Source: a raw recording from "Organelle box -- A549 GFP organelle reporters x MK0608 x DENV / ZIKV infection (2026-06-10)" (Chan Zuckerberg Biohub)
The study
Live human A549 lung adenocarcinoma cells carry one GFP organelle marker and one mCherry virus reporter. Wells combine the antiviral MK-0608 (blocks viral genome replication) or its solvent DMSO with no infection or the matching virus.

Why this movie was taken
It is one of nine fields from well 08, uninfected with DMSO, a control for wells with dengue virus, the drug or both. It was not chosen for what it shows and may be uneventful. Top left: GFP-TOMM20 (mitochondrial outer membrane), maximum projection that may miss part of the cells' depth. Top right: label-free phase, one plane. Bottom left: mCherry pAL40, a dengue infection sensor; from general knowledge, not the record, such sensors sit in the endoplasmic reticulum and enter the nucleus once cut by viral protease. Bottom right: merge, GFP green, mCherry magenta. Spinning-disk confocal, 0.352 µm per pixel. Only 4 frames, at 0, 6, 12 and 18 h after the first; cells can move, divide or detach unseen between them. Fluorescence is shown at gamma 0.7 with fixed contrast; the brightest parts can saturate. Bleaching, drift and focus are uncorrected.

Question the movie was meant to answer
Without virus or drug, what do the mitochondria, the sensor's distribution and the cell layer look like over 18 h, and does anything change?

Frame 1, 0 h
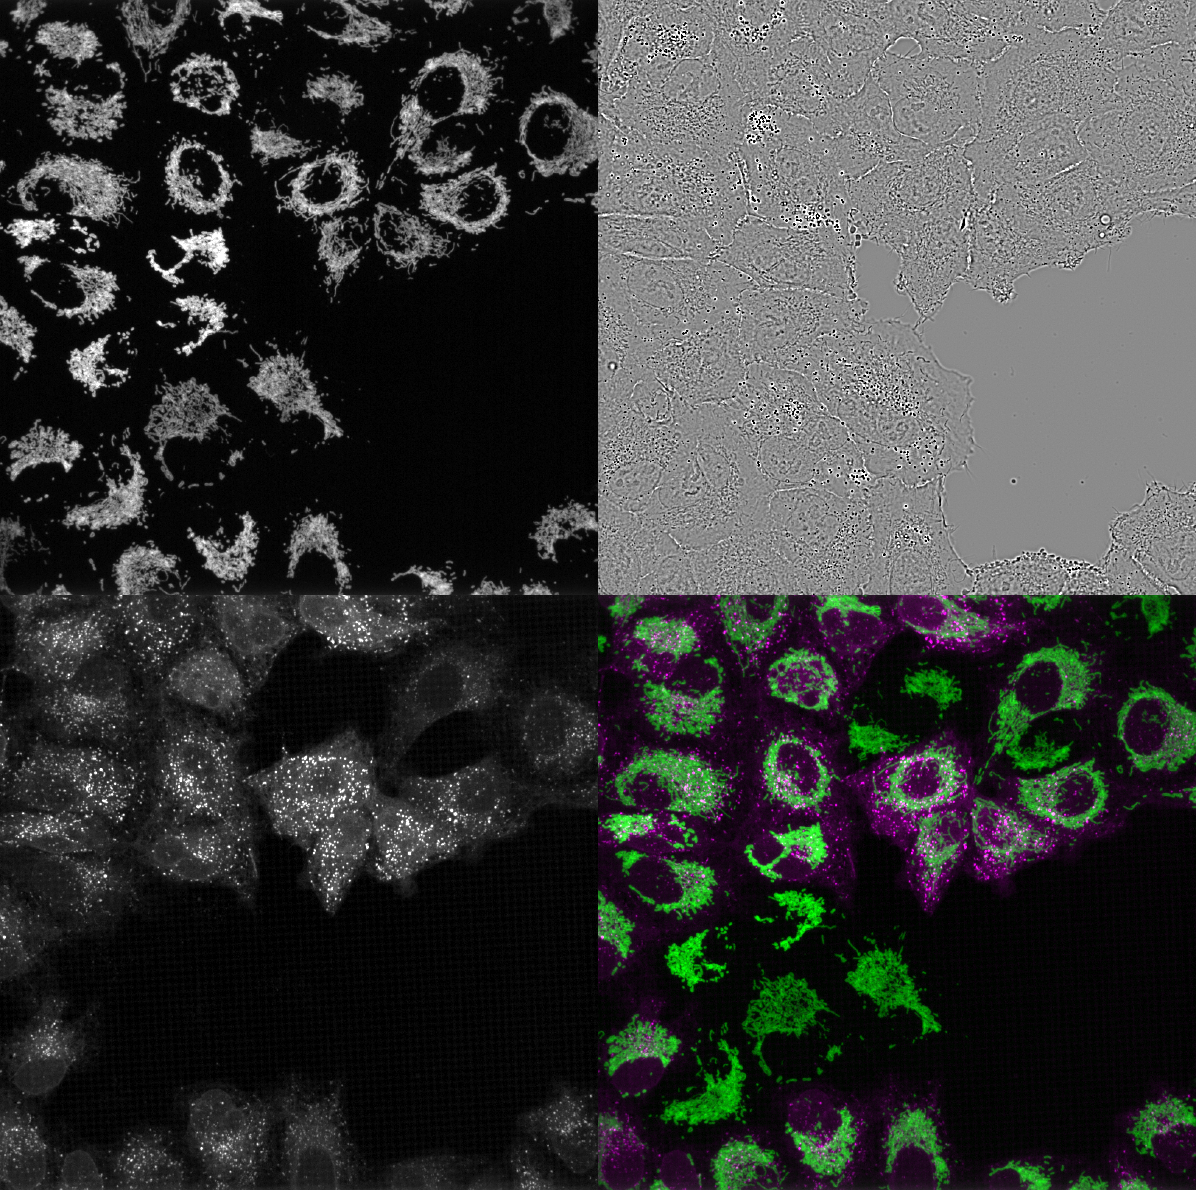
These A549 cells, a lung epithelial line, form a flat sheet with a cell-free gap, and with no virus or drug present they show the baseline against which infection would be judged. GFP-TOMM20 marks the outer membrane of mitochondria, which make ATP and normally fuse, divide and travel along microtubules. In most cells they form threads crowded around the nucleus, as a full ring or a cap on one side, with short pieces farther out. A few cells have brighter, clumped mitochondria, perhaps from higher reporter expression, cell thickness or stress; one frame cannot say which.

The dengue sensor should move into the nucleus when viral protease cuts it. Here it varies greatly between cells: several beside the gap have mitochondria but almost no sensor. Expressing cells show cytoplasmic haze, which outlines the nuclear envelope in several of them as an ER-linked sensor should, and bright puncta, probably mCherry collected in aggregates or in lysosomes, where it stays fluorescent (PMC3931630). Some nuclei carry faint signal. One near the lower left is brighter than the thin cytoplasm on its far side but dimmer than the sensor-rich cytoplasm capping it, so a weak nuclear glow alone cannot prove infection.

Phase shows spread cells in contact, with thin, ruffled margins at the gap. Some hold dense granules, possibly lipid droplets or other vesicles. The free edge gives cells room to migrate, so the next frames can test whether the gap closes.

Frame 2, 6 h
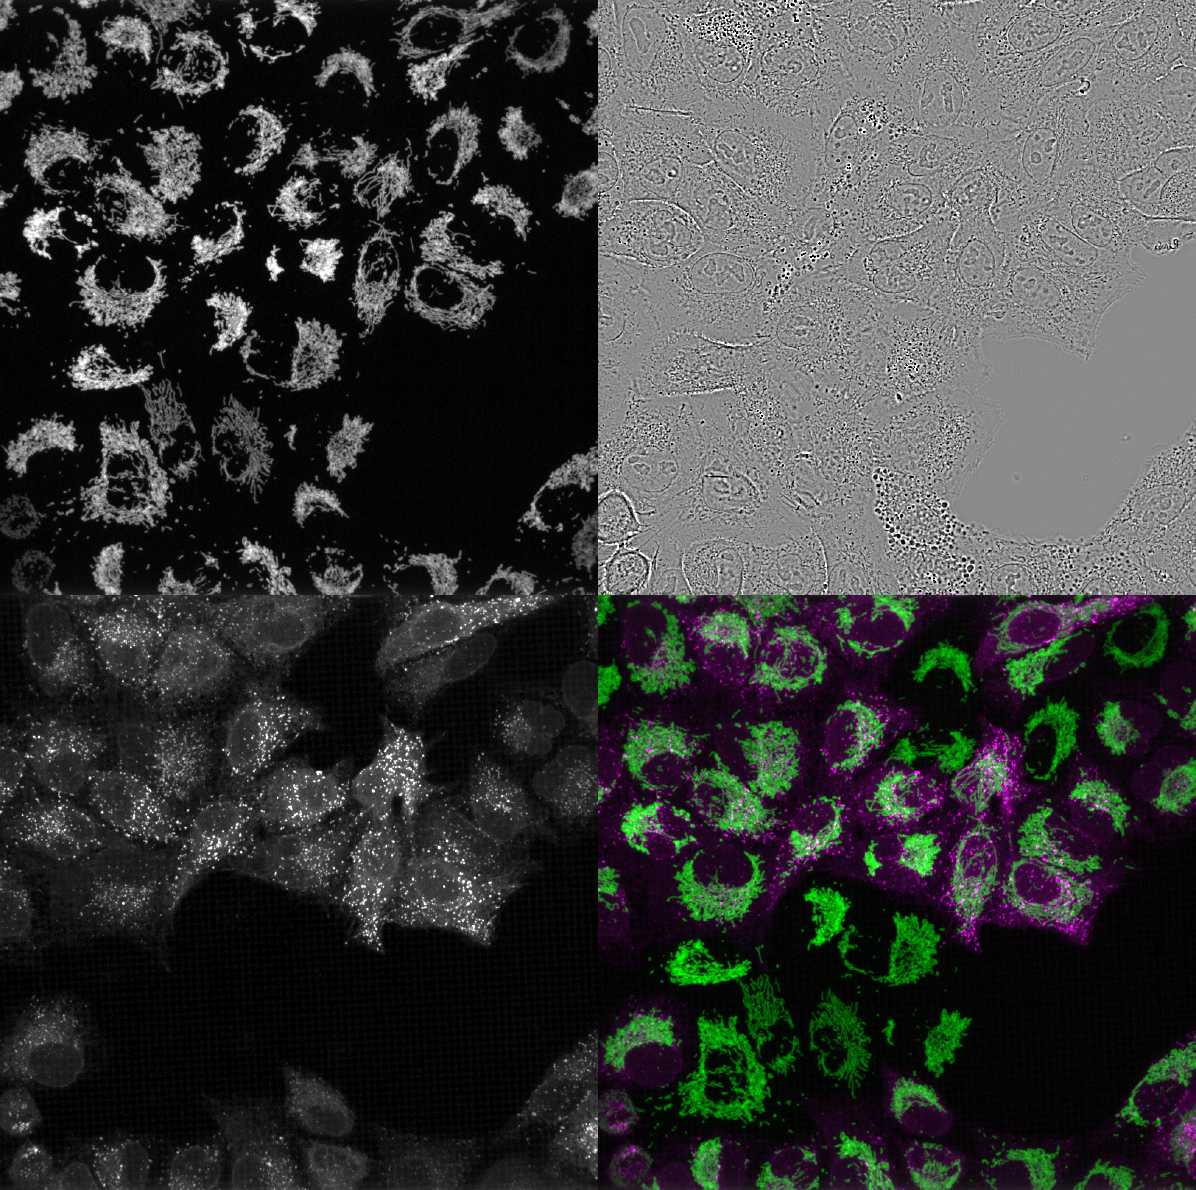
The sheet is closing its gap: cells now fill the small side opening, and both the upper and lower margins of the main gap have moved inward, cutting the open area in view from roughly 7,200 to 4,400 µm². Broad, thin margins at the edge fit crawling by actin-driven lamellipodia, with the cells behind keeping contact, though spreading and division may also contribute. At the lower left, two small, rounded neighbours share unusually dim GFP-TOMM20 where one dim cell lay earlier, and each has part of its sensor signal massed in bright clusters. They are probably daughters of a division between frames, which would mean these cells are still cycling.

Mitochondria remain threadlike and gathered around nuclei, mostly as one-sided caps, with no general fragmentation. Bright, clumped networks are still present. Two sensor-poor cells near where bright, clumped cells lay at 0 h now hold smoother caps; if they are the same cells, that state is neither rapidly lethal nor fixed.

The dengue sensor stays patchy and punctate, with sensor-poor cells still bordering the gap. Some nuclei still show faint signal, but there is no sheet-wide move into nuclei, as expected without viral protease. Nuclei and nucleoli are clearer in phase probably because focus shifted.

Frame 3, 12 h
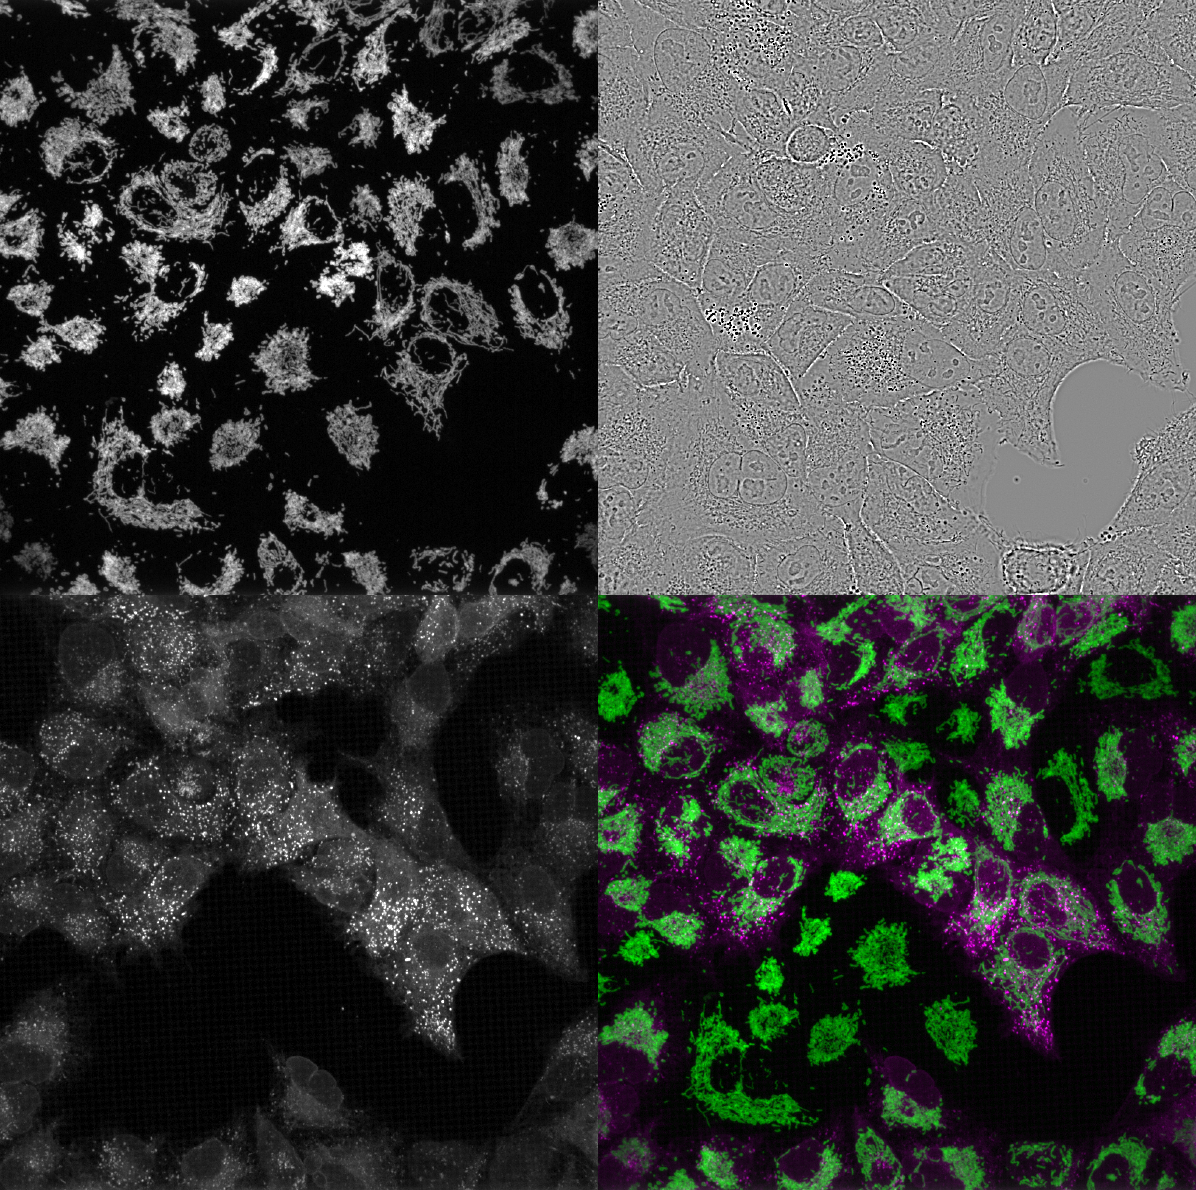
The sheet is still closing its gap, now roughly 1,700 µm² in view: a projection tipped by sensor-rich cells has pushed about 40 µm in from the upper margin. Near the right side, opposing cells have come within about 6 µm and are joined only by fine processes, nearly pinching off a side remnant of the opening that runs out of view. The tip cell tapers forward and its mitochondrial threads extend toward the point. Microtubule transport probably carries them that way as the cell polarizes, though they may simply follow its new shape.

The dim pair at the lower left has flattened into the sheet, strengthening the case that they were recently divided daughters. A new rounded cell lies in the upper sheet, and another with thick borders sits below the gap. Either could be entering mitosis or losing adhesion. The large sensor-poor cell at the lower left shows two touching nuclei, with a thin mitochondrial thread along the cleft between them.

Mitochondria in several sensor-poor cells behind the edge now form tighter clusters, perhaps from crowding, while a few cells hold bright, blob-like mitochondria. Most networks stay threadlike. The sensor remains patchy and punctate, with no general nuclear shift, so this uninfected baseline holds despite active movement.

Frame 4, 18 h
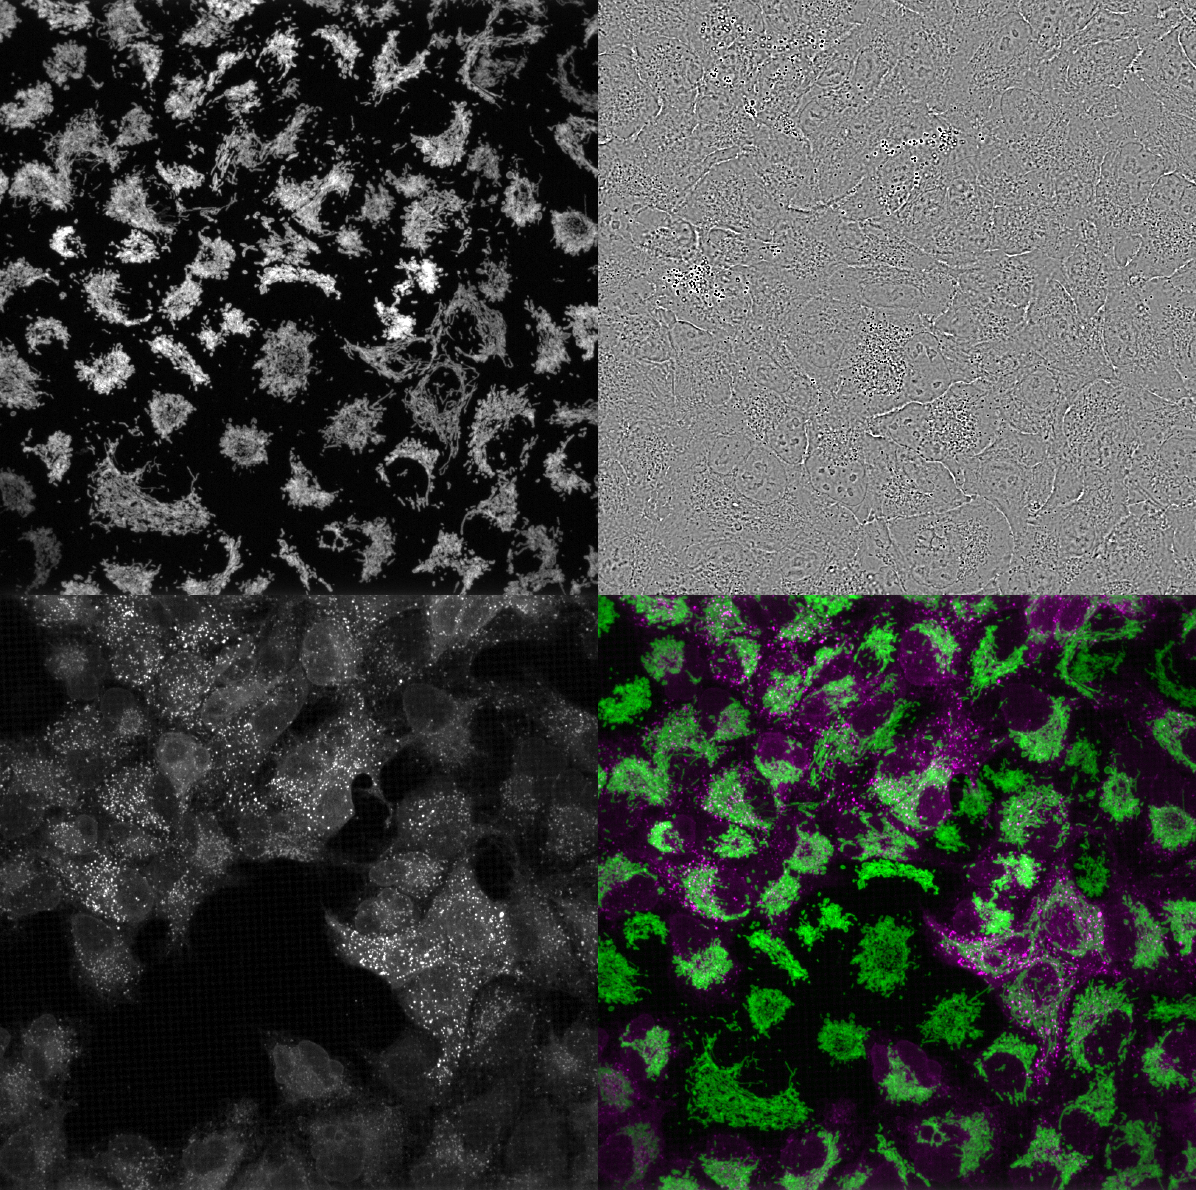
The sheet has sealed its gap: phase now shows continuous cells and borders where open space lay at 12 h. The sensor-dark area that remains is therefore occupied by non-expressing cells, as their TOMM20-labelled mitochondria show. Crawling from several sides probably closed the opening, with spreading helping. The sensor-rich leading cell keeps its tapered point and forward-reaching mitochondria, now among neighbours, so its polarity has outlasted the free edge.

Neither cell that was rounded or thick-bordered at 12 h is still recognisable in that form. They may have divided and flattened or detached; the 6 h interval hides which.

More mitochondria now sit as compact one-sided caps, and the large sensor-poor cell at the lower left has gathered its L-shaped network beside its nuclear region. Crowding and repositioning of the microtubule centre could explain this. The brightest clumped networks persist without sheet-wide fragmentation. The sensor stays punctate with occasional nuclear signal, so the uninfected baseline is a moving, healing layer without a general nuclear shift.

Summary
This uninfected A549 sheet closes a cell-free gap while staying attached and crowding. The open area in view falls from roughly 7,200 µm² at 0 h to 4,400 at 6 h, 1,700 at 12 h and none at 18 h. By 6 h both margins have advanced and the small side opening is filled. By 12 h a tapered, sensor-rich cell leads a projection, and opposing cells farther along are linked only by fine processes. By 18 h phase shows continuous cells. Thin margins fit lamellipodial crawling, probably with spreading and some division: a likely daughter pair appears at 6 h and has flattened by 12 h.

Mitochondria supply ATP and are positioned largely along microtubules. GFP-TOMM20 shows many open perinuclear rings and caps at 0 h, but mostly compact one-sided clusters by 12–18 h, as the cells pack more densely. Long threads persist in the leading group. The dengue sensor, built to report viral protease by entering the nucleus, remains patchy and punctate, with no protease-like shift across the sheet.

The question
The movie answers this partly. Without virus or drug, the layer changes substantially: all four frames show the gap closing and density rising. An approximate count of mitochondrial clusters goes from 47 to 86, and from 59 to 80 in another field of this well that had no gap, so filling the gap is not the only cause. Mitochondria go from rings and caps at 0 h to more compact clusters at 12 and 18 h, without sheet-wide fragmentation, although taller cells seen in projection could exaggerate the compaction. The sensor stays cytoplasmic and punctate in most expressing cells, with some faint nuclear signal in every frame and many sensor-poor cells. Its puncta dim by about a fifth over 18 h, here and in that second field, so bleaching, focus or turnover could be responsible. In a dengue-infected field without drug, by contrast, many nuclei fill evenly from 6 h and far outshine their emptied cytoplasm, as expected when protease frees an ER-anchored reporter (PMC9640912). No cell here does this. Mitochondrial clustering and faint nuclear signal therefore cannot by themselves indicate infection, but strong, even nuclear filling can be told apart from this baseline. Six-hour intervals hide individual cell histories, and these few fields cannot settle variability or a solvent effect.

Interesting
1. The large sensor-poor cell at the lower left appears to hold two touching nuclei in all four frames, most clearly at 12 h, with a thin mitochondrial thread in the cleft. If binucleate, it became so before filming, perhaps by failed cytokinesis; one lobed nucleus or two overlapping cells remain possible (moderate confidence). DNA and membrane dyes with imaging every 10 minutes would tell.

2. Sensor-poor cells form a contiguous patch beside the former gap throughout, yet carry GFP-TOMM20. They may be a clone that lost or silenced the sensor and would be blind to infection (patch clear, cause uncertain). mCherry sorting, sensor-DNA PCR and viral-antigen staining after infection would test this.

3. The sensor-rich leading group keeps long, sparse mitochondrial threads at 12–18 h while sensor-poor neighbours hold compact clusters. Sensor-expressing cells deeper in the sheet are compact too, which favours edge position, spreading or clonal difference over a sensor effect (pattern moderate, cause low). Sorted high- and low-sensor cells, plated at matched densities with and without a scratch and imaged in 3D with labelled microtubules, would separate these causes.

